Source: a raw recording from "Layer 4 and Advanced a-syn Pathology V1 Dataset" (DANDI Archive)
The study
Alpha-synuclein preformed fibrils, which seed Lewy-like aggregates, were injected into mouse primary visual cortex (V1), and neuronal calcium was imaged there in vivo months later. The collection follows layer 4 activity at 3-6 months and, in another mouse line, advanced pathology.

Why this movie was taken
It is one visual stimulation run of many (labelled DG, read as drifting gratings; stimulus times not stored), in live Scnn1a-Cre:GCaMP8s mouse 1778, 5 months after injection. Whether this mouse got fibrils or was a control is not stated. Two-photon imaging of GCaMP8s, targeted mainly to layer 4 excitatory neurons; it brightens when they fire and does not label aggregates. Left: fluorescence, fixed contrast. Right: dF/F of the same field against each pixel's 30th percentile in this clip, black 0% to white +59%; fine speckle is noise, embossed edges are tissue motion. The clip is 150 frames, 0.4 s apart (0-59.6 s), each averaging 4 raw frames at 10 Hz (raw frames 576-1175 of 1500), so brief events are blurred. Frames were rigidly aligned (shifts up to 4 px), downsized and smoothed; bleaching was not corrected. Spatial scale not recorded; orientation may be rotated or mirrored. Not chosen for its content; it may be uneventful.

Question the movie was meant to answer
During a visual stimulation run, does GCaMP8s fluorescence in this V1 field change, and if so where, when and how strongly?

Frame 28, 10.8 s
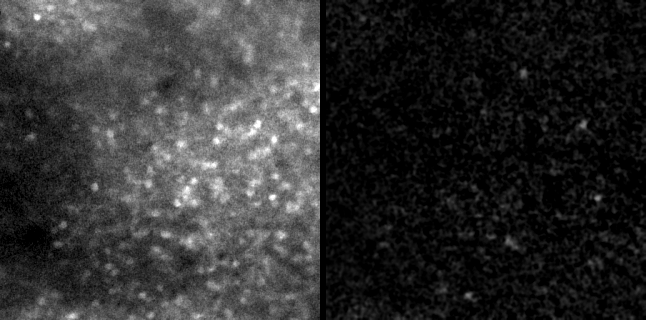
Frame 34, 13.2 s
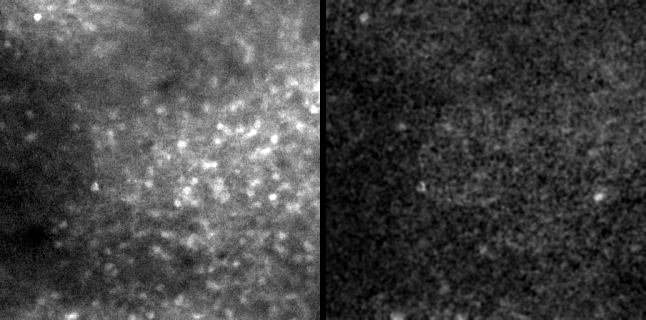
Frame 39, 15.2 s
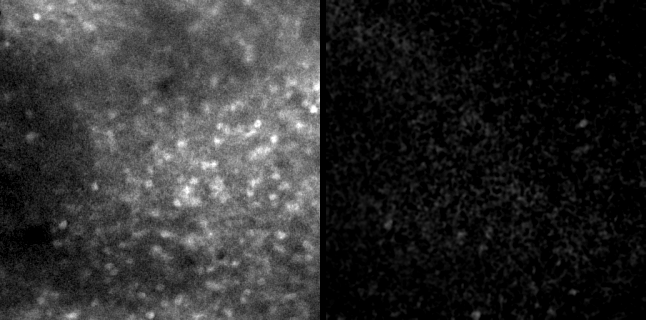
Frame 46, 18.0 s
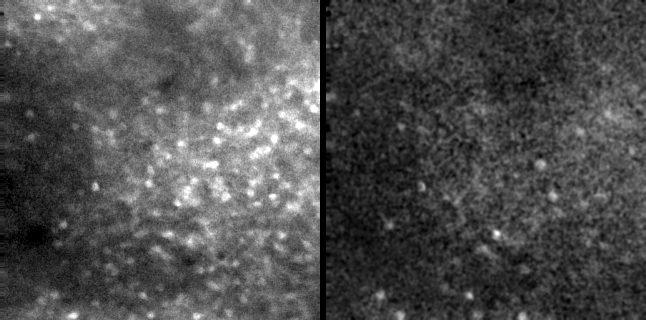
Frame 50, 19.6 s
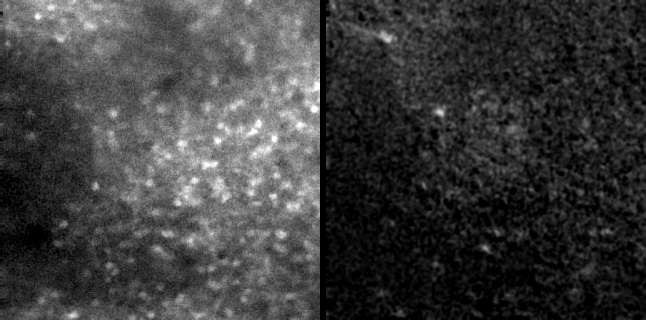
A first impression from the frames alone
Sets of neurons active early in the clip seem to fire again about 27-28.5 s later, partly in the same order. Seen by eye across the sheets: two somata toward the bottom margin and the elongated signal in the lower dense tissue are raised at 10.0 s. Signals at matching positions return at 37.2 s, the elongated one faintly. The dense-region plateau cell of 9.2-10.4 s is raised again at 38.0 s. The flank-border soma is up at 13.2 s and 41.2 s. A lower-field soma at 16.8 s and a bottom-margin soma at 18.0-18.4 s reappear in that order at 45.2 s and 45.6-46.0 s. Inference: this is close to seven of the 4 s cycles, so a repeating stimulus list may be re-recruiting the same tuned cells, and the movie would then contain its own trial structure. Spontaneous reactivation of an ensemble is a rival. With many cells and a 4 s rhythm, some matches are expected by chance. Some of these cells also fire at other times.

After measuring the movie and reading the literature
Few cells refire after 28 seconds, cause untested
In one minute of mouse visual-cortex imaging, six of 90 measured cells have strong flashes that recur about 28 seconds later; this is borderline more than a four-second rhythm gives by chance, the rest of the population shows no such repeat, and without the stimulus times its cause cannot be tested.

The needed test cannot be run: stimulus times are not stored, so whether a repeating stimulus list re-recruits these neurons is untested.

What is seen is modest. Six of 90 measured cells make seven pairs of strong transients about 28 s apart; five were named by the first reader, one was not. The paired signals are the same somata, within 1-3 pixels, without meaningful motion or duplicated frames. The plateau cell returns at half strength, the elongated signal is weak, and several cells fire at other times too. I ran no formal order test; the one order checked is kept, with different spacing.

A 4 s rhythm dominates the clip. It is the top spectral peak here and in three of four other grating runs, and not in the one spontaneous run; I infer a stimulus cycle. Events then fall on a 4 s grid, so matches at multiples come cheaply.

Is 28 s in excess? Measures disagree. Against: population similarity (p=0.31), recurrence of all active cells (7/79 against 5.6, p=0.35), event pairs at lower thresholds, and an any-lag p near 0.25 after neuropil regression, where four cells carry everything. For: strong transients at thresholds 7-10, with p=0.061 after correction for threshold and lag, or 0.005 with the cycle boundary moved by 2 s. I read this as a borderline excess in a few strong cells. A repeat in 20% of cells would have been caught, one in 5% mostly not. None of five other movies shows it, but they have the same blind spot.

A strict 28 s list fits poorly: of cells active at 8-12 s, two return after 28 s and three after 32 s, and only 6 of 42 early activations return at 28 s. The strongest cycle pairs lie at 24, 28 and 32 s, as gratings shuffled within blocks would give, a design used in the nearest paper (PMC6971207). That combined class is not significant (p=0.13) and was chosen after looking. Shuffled re-driving and coincidence are nearly equal favourites.

Frame averaging, alignment and smoothing could blur events but have no reason to create a 28 s lag; coarser 0.8 s bins give a similar answer. Excerpting matters more: in 60 s, only eight cycles can have a partner 28 s later, so two cycle pairs can make the peak.

Both leading readings are ordinary visual physiology. I found no source paper, and whether this mouse received fibrils is unknown, so nothing here bears on synuclein.

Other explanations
1) Coincidence of sparse, stimulus-gated firing on a 4 s grid, plus selection by eye. About 40%. For: checks, thresholds 4-6 in a check, any-lag p about 0.25 in a check, nothing left outside the named cells. Against: strong-transient excess with corrected p=0.061 or 0.005, and a sixth cell the reader did not pick.
2) A fixed list repeating every 7 cycles (28 s), as the first reader proposed. About 10%. For: 28 s is the top lag for strong transients, in consecutive early cycles 2 to 6. Against: cycle 2 splits, cells 81 and 85 returning at +28 s and 16, 17, 71 at +32 s; only 6 of 42 active cell-cycles in cycles 0-7 return at +28 s, none from cycles 0, 1, 3, 7 at that threshold, though the weaker flank cell fits 3->10. A repeat in 20% of cells was detected 12/12, 10% 8/12, 5% 1/12.
3) Spontaneous reactivation of an ensemble. About 5%. For: cells pair together in 2->9 and 4->11. Against: events stay within the 4 s cycle; untested without stimulus times.
4) Motion, splicing or misidentified somata. About 2%. Against: checks.

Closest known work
PMC6971207 (opened at passages) is nearest: tuning measured with eight drifting directions in pseudo-random order within a block, six times, in a study that includes Scnn1a-Cre layer 4 calcium imaging in V1. Same: area, stimulus type, cell class in part. Differs: 3 s on and 5 s gray; layer 4 imaging was endoscopic; no synuclein; I saw no lag analysis. 
PMC7092962 (opened at passages): two-photon imaging by depth in mouse V1; gratings drive most cells down to layer 4, conditions generally repeated at least 8 times. Differs: 6.5 s stimuli, 13 s blanks. 
PMC8376248 (opened at passages): layer 2/3 V1 ensembles, spontaneous and evoked, persist over weeks; one grating at random intervals. Differs: layer, statistically detected ensembles. 
PMC8643497 (opened; only references matched my words): cortical circuits after intrastriatal synuclein seeding, from its abstract. 
PMC11507930 (opened at passages): survival of inclusion-bearing neurons; no functional imaging found. 
Left as new: nothing beyond one clip's possible trial structure.

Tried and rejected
Not possible: stimulus alignment, and correlation over the full 1500 raw frames. Not run: a formal order test. 
Raw population-vector lag curves were dominated by the 4 s rhythm or slow drift, so I used detrended cycle vectors with whole-cycle shuffles. 
My first version called this mostly chance; the threshold-and-lag correction then run weakened that, so I withdrew it. 
Named-cell autocorrelation at 28 s (mean 0.43 against 0.08 for other cells) is circular, since those cells were picked for that match. 
Leave-out: the excess fails after dropping two cells (p=0.16); with shuffles trimmed the same way it survives two (p=0.012) and fails at four (p=0.20). 
Lag 32 s also rises in some variants: p=0.029 and 0.042 at floors 2 and 6; any-lag p=0.021 at threshold 7 without named cells.

